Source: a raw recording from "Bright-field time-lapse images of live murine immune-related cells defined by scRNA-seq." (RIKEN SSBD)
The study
The depositors filmed single live mouse cells, isolated each with an automated cell picker, and profiled it by single-cell RNA sequencing, which gave its type. One set covers three cell lines (T cell, leukemia, hematopoietic progenitor); the other covers primary blood CD4+ T, CD8+ T and B cells.

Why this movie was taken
It is one of many recordings in a collection linking label-free images to sequencing-defined cell type, and was not chosen for any event. The cell was assigned to the leukemia line; the file name suggests the three lines were imaged as a mixture. Single panel, greyscale bright field, 20x objective, one focal plane. There is no reporter: brightness is optical contrast and depends on focus. 30 frames, 1 min apart, 0 to 29 min. The field is a 32 x 32 µm crop, enlarged 4x (bicubic) to 0.08 µm per pixel, so the enlargement adds no detail; contrast is fixed and no frames were dropped or averaged. The crop appears re-centred on the cell, so travel cannot be measured. No treatment is recorded; medium, temperature and substrate are unknown.

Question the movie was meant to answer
What do the outline, size, surface and internal texture of this cell look like over 29 min, and do they change?

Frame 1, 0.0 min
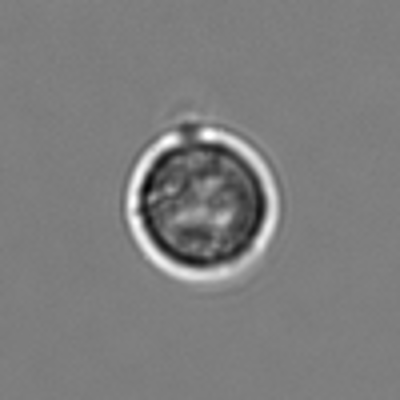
This is a single mouse leukemia-line cell, a blood-derived cell of a kind usually grown in suspension. With little substrate pulling on it, such a cell is shaped by its actomyosin cortex, the thin contractile layer under the membrane. Cortical tension and internal pressure round it up, while local actin growth or membrane detachment can push out ruffles or blebs. In cells of this kind a large nucleus usually fills most of the volume, leaving a narrow band of cytoplasm for mitochondria and vesicles. The recording is an undisturbed baseline: it asks how steady the outline, surface and interior are over half an hour.

At the start the cell is rounded and unpolarised, about 10 to 11 µm across, with a mostly smooth margin that suggests an intact membrane under even tension. The interior is unevenly textured, as expected of chromatin, nucleoli and organelles overlapping in one focal plane, but no nuclear border can be traced, so I cannot assign the individual patches or the cell-cycle stage. The clearest asymmetry is a small spot that interrupts the bright edge at one point and extends slightly beyond it, with a faint arc outside. It could be a short protrusion, a small bleb or a particle stuck to the surface; whether it changes or persists should help separate these. Two weaker irregularities suggest the surface is already folding: a fine streak runs inward from one flank, and the edge roughly opposite the spot is dimmer, with a faint band outside it.

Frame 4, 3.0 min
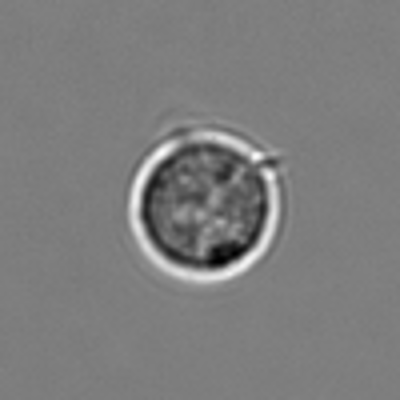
The cell keeps its round shape while a small part of its surface remodels. By 3 min a narrow projection interrupts the margin and reaches roughly 1 to 2 µm outward, at a site where only a bright point was visible at 2 min. The earlier spot persists nearby, flatter and fainter, so the new projection is not that spot carried around by rotation. Growth within about a minute would suit actin polymerising into a microvillus-like spike, and the narrow form fits this better than a rounded bleb, but a particle or a protrusion rolling into focus remains possible.

The unchanged diameter and smooth remaining margin argue against general swelling or contraction, so the cortex probably still holds tension. Inside, the texture rearranges from minute to minute, and a dark patch under the membrane, about 110° around the margin from the projection and roughly opposite the persisting spot, becomes more prominent after 1 min. Organelles may be gathering there, but cell rolling or a small focus shift could also reveal it.

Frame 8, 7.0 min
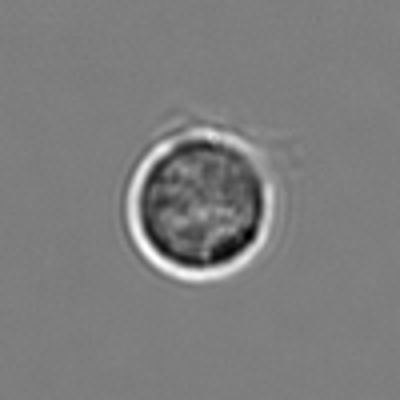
The cell keeps remodelling one patch of its surface while the rest of the cortex stays round and of similar diameter. The narrow projection is gone from the margin by 4 min, when a thin bright arc lies just inside the edge there. A small rounded bump follows at 5 min, then a faint trace at 6 min. By 7 min the edge there is weak, with faint wisps reaching 2 to 3 µm outward. This recurrence weakens my earlier preference for a single microvillus-like spike: a thin actin-driven ruffle, folding and re-extending, fits better, though short-lived blebs or a loosely attached particle remain possible. The wisps are too faint to show whether they are membrane, and nothing shows the membrane has ruptured.

The dark patch persists in every frame while spreading along the cortex, so it is probably a real cluster of organelles or dense cytoplasm. Its nearly fixed position, and that of the small outer spot seen from the start, argue against much in-plane rotation. The patch lies about a quarter turn from the active site, so the two do not mark a front and a rear, and the cell has not elongated.

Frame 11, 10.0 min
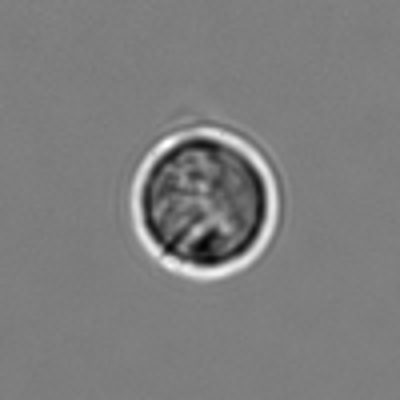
The cell activates a new stretch of its surface while staying round and about the same diameter. The edge that was weak at 7 min is continuous again by 8 min, which suggests that membrane folds were retracted or moved out of focus, and argues against lasting damage there. The small outer structure seen from the start stays at its own place on the margin. At 8 min faint extra wisps stand beside it, and by 10 min it has faded to a thin arc, so it is either flattening or slipping out of focus.

At 10 min a new break marks the margin near the dark patch, far around the cell from the site that was active until 7 min, and fine streaks run inward from it. These are probably folds or ruffles on the upper or lower surface seen through the cell; rearranged organelles or optical fringes from the edge could look similar. The dark patch has also moved some 30° along the cortex and slightly inward by 10 min. The outer structure did not move with it, so simple in-plane rotation of the whole cell does not explain the shift; transport of the contents, or tilting, could.

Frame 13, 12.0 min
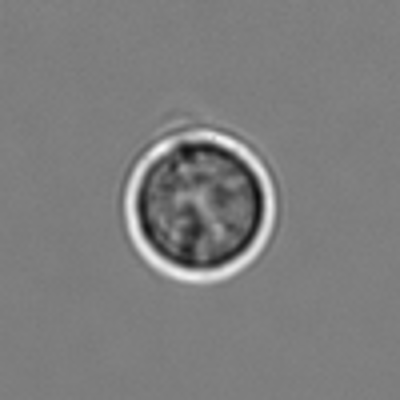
The cell smooths one active patch of its surface within a minute while remaining round and nearly constant in size. By 11 min the margin break and the streaks running inward from it are gone, and that stretch stays continuous at 12 min. The break and streaks disappearing together fits the idea that they belonged to one transient fold or ruffle, flattened by cortical tension or carried out of focus. It also makes stable internal fibres or lasting membrane damage less likely.

The interior reorganises too: the dark patch lies just inside the cortex at 11 min, then becomes narrower and more broken up by 12 min, reaching toward the cell centre. The organelle cluster I proposed may be dispersing, but tilting or a focus change could produce the same pattern, so its identity is less certain now. A new dark spot appears under the opposite margin at 12 min, beside the persistent faint outer arc, perhaps where membrane is folding again.

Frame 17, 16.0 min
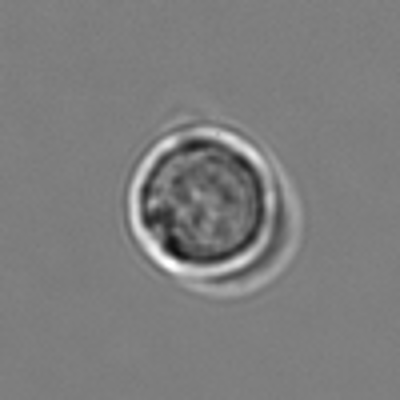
The cell has broken its round outline with a broad, shallow protrusion, the largest surface change so far. Between 15 and 16 min a smooth, pale crescent appears along roughly a third of the margin and reaches about 2 µm beyond the still-visible edge of the cell body. That stretch of edge had already dimmed at 14 min and become uneven, with faint wisps outside it, at 15 min, so the cortex there was probably changing beforehand. Pressure could have lifted membrane off a weakened cortex as a wide bleb, which would explain the smooth front and lack of granules. A thin actin-driven lamella is the main alternative; whether it retracts should help decide. The body has hardly shrunk, so little volume need have moved.

Meanwhile the dark patch gathers again under the cortex by 13 min, spreads along it and forms dense clumps beyond one end of the crescent at 16 min. This weakens my suggestion that it was dispersing. The dark spot under the opposite margin has merged into the rim without an obvious new fold.

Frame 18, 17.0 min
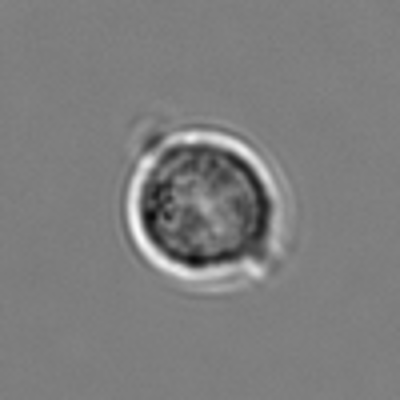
The cell withdraws most of the broad crescent within a minute and is left with a short, pointed projection from the same stretch of cortex. At 17 min only faint arcs remain where the crescent's flanks were. Between them the dark rim of the cell body opens into a tapered extension reaching roughly 1.5 to 2 µm, so cytoplasm probably continues into its base. Speed alone does not identify the crescent: blebs typically expand in 10 to 30 s and retract over 1 to 2 min (PMC4632591), close to the frame interval. A bleb usually shrinks as a rounded bulge, however, as the cortex re-forms beneath it. Collapse into a peak fits a thin actin-driven sheet folding or gathering better, so I now favour a lamella or ruffle over the bleb I suggested at 16 min, although a bleb retracting unevenly, or tilting of the cell, remains possible.

On the roughly opposite margin, the small outer structure that had been a faint arc now stands out as a dark spot with wisps beyond it, and lies some 25° farther along the margin. It has probably moved with the surface, or into focus as the cell tilted, although a second fold arising beside it cannot be excluded. The dense clumps now appear as separate granules under the cortex, consistent with organelles shifting or coming into focus. The body's diameter is nearly unchanged, so remodelling remains superficial.

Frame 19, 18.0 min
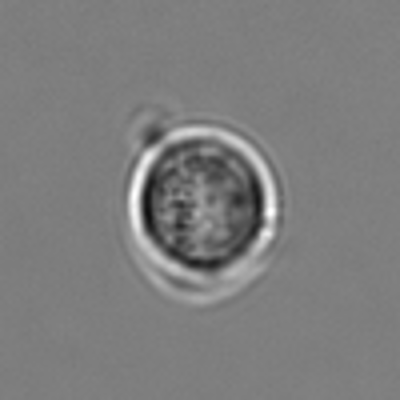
The cell now extends a broad sheet beside its previous protrusion site, so the active stretch of cortex has shifted along the margin. By 18 min the pointed projection is gone and a continuous edge closes its base. Two bright points lie in the edge some 15 to 35° beyond that base, on the side away from the sheet, perhaps small folds. Where a faint flank arc lay at 17 min, a smooth crescent now stands about 2 µm beyond the cell body. Loss and growth side by side within a minute fit a ruffle travelling along the cortex, with actin assembling ahead and disassembling behind. A second wide bleb, or the same sheet seen at a new tilt, remains possible.

The dark spot on the opposite side has barely moved and now sits just outside the rim, with a curved outline beyond it. This argues against in-plane rotation and suggests a small protrusion or attached particle. The granules lie about 1 µm farther from the cortex, through transport or rolling. The body remains round and close to its former diameter.

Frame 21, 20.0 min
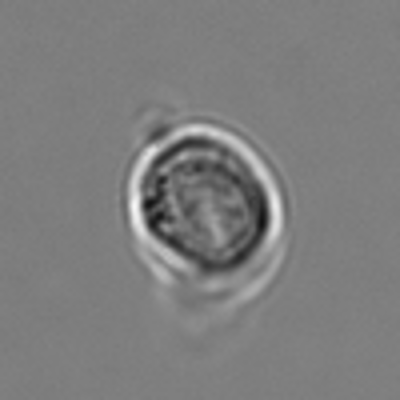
The cell now deforms its body as well as its surface, and keeps rebuilding thin protrusions from the same part of the cortex. At 19 min the crescent had shrunk to a narrow pale band, while a pointed fold stood out near the two bright points. By 20 min that fold is gone and a sheet stands where the crescent was, its two flanks converging on an open, blurred front with faint wisps up to about 4 µm from the body. This back-and-forth corrects my ruffle travelling one way: neighbouring stretches of cortex more likely extend and fold in turn, or one sheet is seen at changing tilts.

The body is slightly elongated and flattened beside one flank, suggesting uneven cortical tension, though tilting could contribute. Dark granules gather between the cortex and a smoother oval with a partly traceable border. The oval could be the nucleus, displacing organelles into the surrounding cytoplasm, but its border runs parallel to the margin, as an optical fringe of the edge would. The outer dark spot stays nearly in place, again arguing against in-plane rotation.

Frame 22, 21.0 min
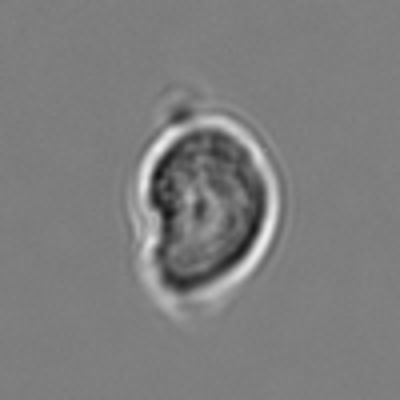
The cell abandons its rounded form within a minute, becoming kidney-shaped, about 14 µm long and 10 to 11 µm wide. The body now fills much of the region where the sheet stood at 20 min, leaving only a small faint fringe at its tip. Cytoplasm has probably moved into the protrusion, perhaps driven by cortical contraction elsewhere, though tilting to a longer profile could contribute. The flattened side has buckled into a notch beside the granules, with a thin arc outside it, consistent with local contraction or a fold. The dent is one-sided, which makes a division furrow unlikely.

The outer dark spot has shifted some 15 to 20° around the margin and now lies about 145 to 150° from the advancing end. With the body elongated, this raises the possibility of a front-to-rear polarity axis, although the spot need not be a true rear structure. The possible nuclear oval is less distinct, and a central dark spot, possibly a nucleolus, stands out; nuclear deformation or a focus change could explain both.

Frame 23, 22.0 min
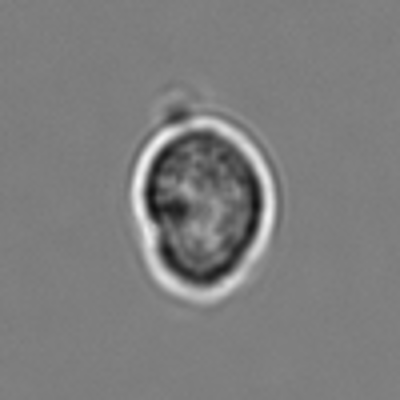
The cell begins to recoil but keeps most of its elongated shape. By 22 min the kidney has become a more symmetrical egg, about 13 µm long and 10 µm wide, some 1 µm shorter than a minute earlier, with a narrow end where the protrusion formed. The thin fringe at that end has given way to a smooth, continuous edge, so the leftover sheet was probably withdrawn or folded into the body surface. The notch has shrunk to a shallow dent and its outer arc is gone. This partial relaxation within a minute suits a temporary contraction or fold and further weakens a division furrow, though tilting could also hide a notch.

Beside the dent, the scattered granules are replaced by one dense patch reaching about 2 µm inward, perhaps gathered organelles or a membrane fold seen through the cell. The central spot is no longer distinct, so my nucleolus suggestion loses support. The outer spot stays almost opposite the narrow end, which keeps a polarity axis possible and argues against much in-plane rotation.

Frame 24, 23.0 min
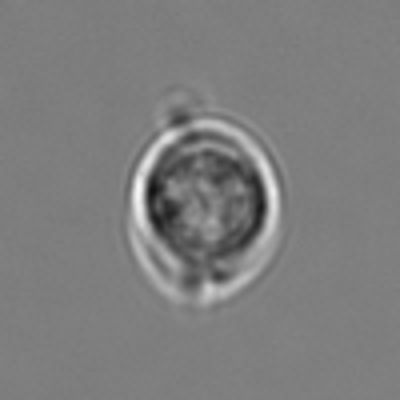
The cell's granular body rounds up again within a minute, to about 9 to 10 µm across, while a clear cap keeps the narrow end extended. By 23 min the dark body rim has pulled back there, leaving a smooth outer edge up to 2 to 3 µm beyond it, so the overall outline remains elongated. Cortical tension has probably driven cytoplasm back out of the protrusion, leaving a thin sheet or a pressure-lifted bleb. The cap spans the former dent, which is no longer distinct. The recoil that began at 22 min has therefore continued, but in the contents more than in the outer membrane.

Two dark spots and a bright streak interrupt the cap near its tip, perhaps folds or trapped organelles, which suits a creased sheet slightly better than a clean bleb. A new arc lies inside the opposite margin, possibly another fold or the border of the retracted contents; tilting could overlap surfaces at both ends. The dense patch persists but is smaller, while the outer spot keeps its place, again arguing against in-plane rotation.

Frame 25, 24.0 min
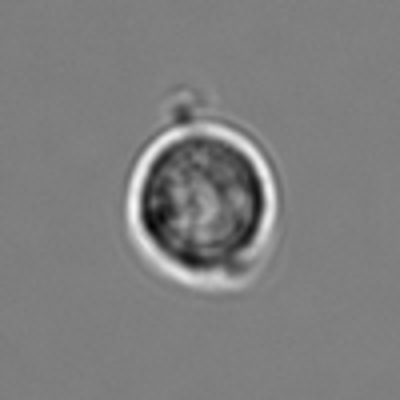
The cell takes back most of the clear cap within a minute and becomes rounder, leaving only a small pocket at one side of the former tip. By 24 min the separate inner and outer edges along one flank have merged into a single margin, while the granular body has lengthened to about 10 to 11 µm. The cap was therefore probably lost both by membrane drawing in and by cytoplasm moving back beneath it. A bleb being reabsorbed or a sheet folding down could each do this; the remaining pocket, with a dark spot at its base, looks like gathered membrane and slightly favours folding.

Dark material now lies under the newly closed margin, perhaps displaced organelles. The arc inside the opposite margin is gone, so it was a temporary border or overlap rather than a stable structure. The dense patch persists, and the outer spot now resembles a short stalk with a paler tip, suiting a small protrusion or tethered particle. Tilting could contribute throughout.

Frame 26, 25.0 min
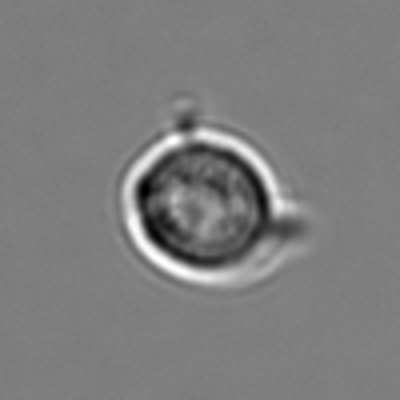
The cell sends out a new projection almost as soon as it has withdrawn most of the cap. By 25 min a dark, blunt process about 1.5 µm wide extends roughly 3 µm from the body, some 30 to 40° around the margin from the pocket seen at 24 min. A thin curved edge joins its flank to the former tip, enclosing a pale, streaked strip like a creased web. The pocket was therefore probably not just a remnant being absorbed: actin may be re-extending and folding that membrane, with the dark process a gathered ridge or a finger of cytoplasm. A clean bleb fits poorly, although tilting could turn a sheet edge-on.

The outer stalk keeps its place, so in-plane rotation did not carry the pocket there. The body's slight elongation has turned toward the projection, and dense material now fills a blunt corner of the cortex roughly opposite it. Both suggest redistributed tension and contents, but the new axis may be as brief as earlier ones.

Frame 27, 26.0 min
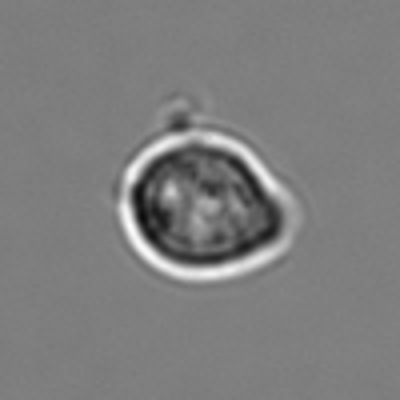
The cell pushes its body into the region of the new projection, repeating the sequence seen from 20 to 21 min: thin membrane first, then cytoplasm. By 26 min the dark process and creased web are gone, and the granular body tapers into a blunt corner there, lengthening to about 12 µm while staying 9 to 10 µm wide. Cortical contraction along the flattened flanks could be squeezing cytoplasm into a locally weaker cortex, while the web folds down or is absorbed into the broader bulge; tilting could contribute. A faint, widened edge around the tip may be remaining thin membrane. The axis suggested at 25 min has therefore lasted another minute.

Opposite the tip, the blunt corner has softened and its dense material lies partly inside the cortex, so those contents are shifting too. The outer spot keeps roughly its place, but the rim beneath it is now continuous, which slightly favours a tethered particle over a cytoplasm-filled stalk.

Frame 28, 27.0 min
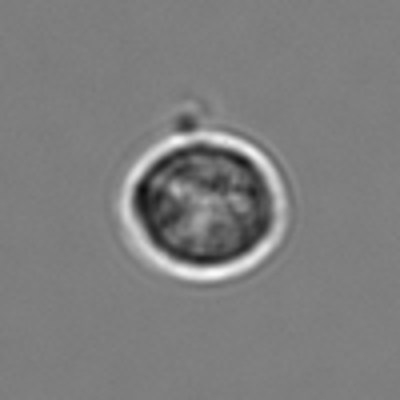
The cell pulls its tapered end back within a minute and returns to a nearly round form, about 11 µm long and 9.5 to 10 µm wide at 27 min. The blunt corner is gone and a smooth, continuous rim closes that stretch. At 23 min the body withdrew and left a clear cap; here no cap or sheet remains, so membrane and cytoplasm probably retracted together as cortical actomyosin tightened over the bulge. Rolling toward an end-on view could also hide a taper. The axis noted from 25 min was therefore brief, and the elongated shapes look like passing deformations rather than stable polarity.

Rounding is not quite complete: a slight corner persists opposite the former tip, and the edge along the neighbouring flattened flank looks broader, perhaps thin membrane there. The dense material near that corner is looser and more patchy, consistent with organelles redistributing or shifting focus. The outer spot keeps its place above an unbroken rim, still slightly favouring a tethered particle.

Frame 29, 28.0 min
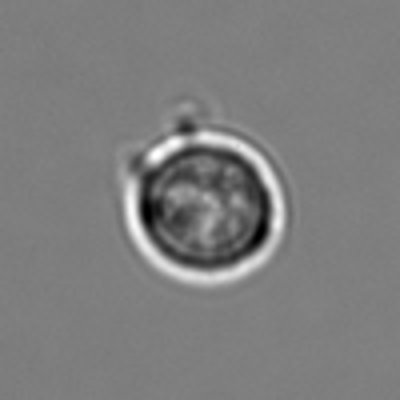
The cell finishes rounding up, and a new small surface structure appears within the same minute. By 28 min the body is nearly circular, about 10 to 10.5 µm across. The flattened flank has curved outward and its broad edge has sharpened, so any thin membrane left there was probably drawn in as cortical tension evened out; rolling could also help.

Some 45° around the margin from the outer spot, where the rim was continuous at 27 min, a dark spot now interrupts it, with faint wisps reaching 1 to 2 µm outside. This is probably a new fold or ruffle, though a particle carried into view is possible. The outer spot keeps its place but now dents and dims the rim beneath it, which weakens my preference for a tethered particle and reopens a short protrusion.

Dense material has formed patches under two roughly opposite stretches of cortex, consistent with organelles pushed aside. A pale arc just inside much of the cortex could be a nuclear border, but an optical fringe is equally plausible.

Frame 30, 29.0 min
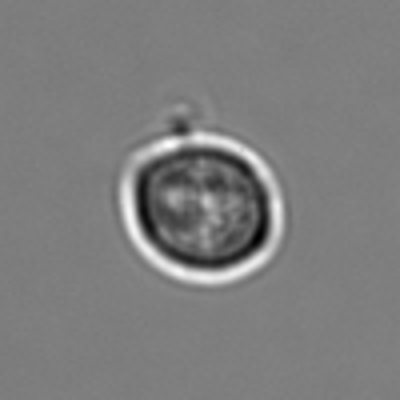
The cell smooths its newest fold within a minute and bulges slightly at the same place. By 29 min the dark spot and wisps seen there at 28 min are gone, the rim is closed, and the body forms a blunt corner, with a flattened flank running toward the outer spot. The cell is now about 11 µm long and 9.5 to 10 µm wide. Cytoplasm probably moved in beneath the membrane, a small repeat of 20 to 21 and 25 to 26 min, which favours a fold over a drifting particle; rolling could contribute. The rounding I called finished at 28 min was only a pause.

One dense patch has spread into an even band under the cortex, while the other persists. The pale inner arc is now a nearly complete ring paralleling the margin, so an optical fringe is likelier than a nuclear border. The outer spot persists, its nature unresolved.

Over 29 min, the cell repeatedly deforms and recovers without lasting polarity, visible rupture or division.

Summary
This leukemia-line cell's shape probably reflects a balance between actomyosin tension, which rounds it, and local actin growth or internal pressure, which pushes membrane outward. Until about 15 min it stays nearly round, about 10 to 11 µm across, while small wisps, breaks and folds come and go at its margin and one small outer structure persists. At 16 min it extends a broad, clear crescent. Sheets and pointed folds then replace one another along neighbouring cortex. By 21 min the body becomes kidney-shaped, 13 to 15 µm long depending on the edge measured, apparently filling the region where a sheet had stood. It starts to shorten at 22 min and its contents draw back by 23 min, leaving a clear cap that is mostly lost by 24 min. A narrow process and web appear at 25 min, the body tapers there at 26 min, and it is nearly round again by 28 min. At 29 min it bulges slightly. The creased, pointed forms suit thin ruffles or sheets better than clean blebs, but blebs typically expand in 10 to 30 s and retract over 1 to 2 min (PMC4632591), so whole bleb cycles could fall between frames; cell rolling also remains possible. Neither rupture nor division is visible.

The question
The movie answers this partly. Outline and surface change clearly: the cell is round at 0 and 12 min, kidney-shaped at 21 min, bears a projection and web at 25 min, and is compact with a blunt corner at 29 min. Size changes little: the projected body area rises about 14% at 21 min, then largely recovers, ending about 5% above its early level, which a change of shape in depth or of focus could explain. Volume cannot be measured in one plane. Internal texture rearranges throughout. The most prominent dense material shifts about 100° around the cortex between 9 and 17 min while the outer structure shifts far less, so whole-cell rotation in the plane does not explain it, although it may not be one continuous cluster. Nucleus and organelles cannot be identified, and focus or rolling could explain much of the rest. Two other isolated cells of this line in the collection are irregular or elongated from their first frames, so this cell's quiet, round first half is not a reliable trait of the line.

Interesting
1. The cell deforms much more after about 15 min. The change is clear, its cause unknown: recovery from handling, warming, light exposure, attachment or spontaneous bursts are candidates. The two other isolated leukemia-line cells deform from the start, so a fixed delay after filming begins is unlikely to be general. A progenitor-line cell from the same plate also becomes more elongated after about 22 min, so a plate-wide influence is possible, but one pair of cells cannot show it. Longer recordings of many cells at controlled temperature, light dose and adhesion would separate these.

2. Clear membrane twice precedes a body bulge at the same region (20 to 21 and 25 to 26 min), with a weaker case at 28 to 29 min. Sheets at 16 and 18 min were not followed within a minute by a comparable bulge, so the sequence is not obligatory. A sheet may mark weak cortex that contraction then fills. I am moderately sure of the order, less of the mechanism. Fast 3D imaging of membrane, F-actin and myosin, with Arp2/3 or myosin inhibition, would test it and distinguish sheets from blebs.

3. One small outer structure can be followed in every frame, as a spot or a faint arc. It stays within about 15° until 16 min, shifts some 25° at 17 min as its contrast rises, and returns to nearly its earlier place by 21 min. The surface opposite remodels repeatedly meanwhile. The 17 min step is the only weak link in its continuity. It could be a lasting protrusion, a tether to the dish or a stuck particle. Membrane dye, gentle flow and correlative electron microscopy could identify it.

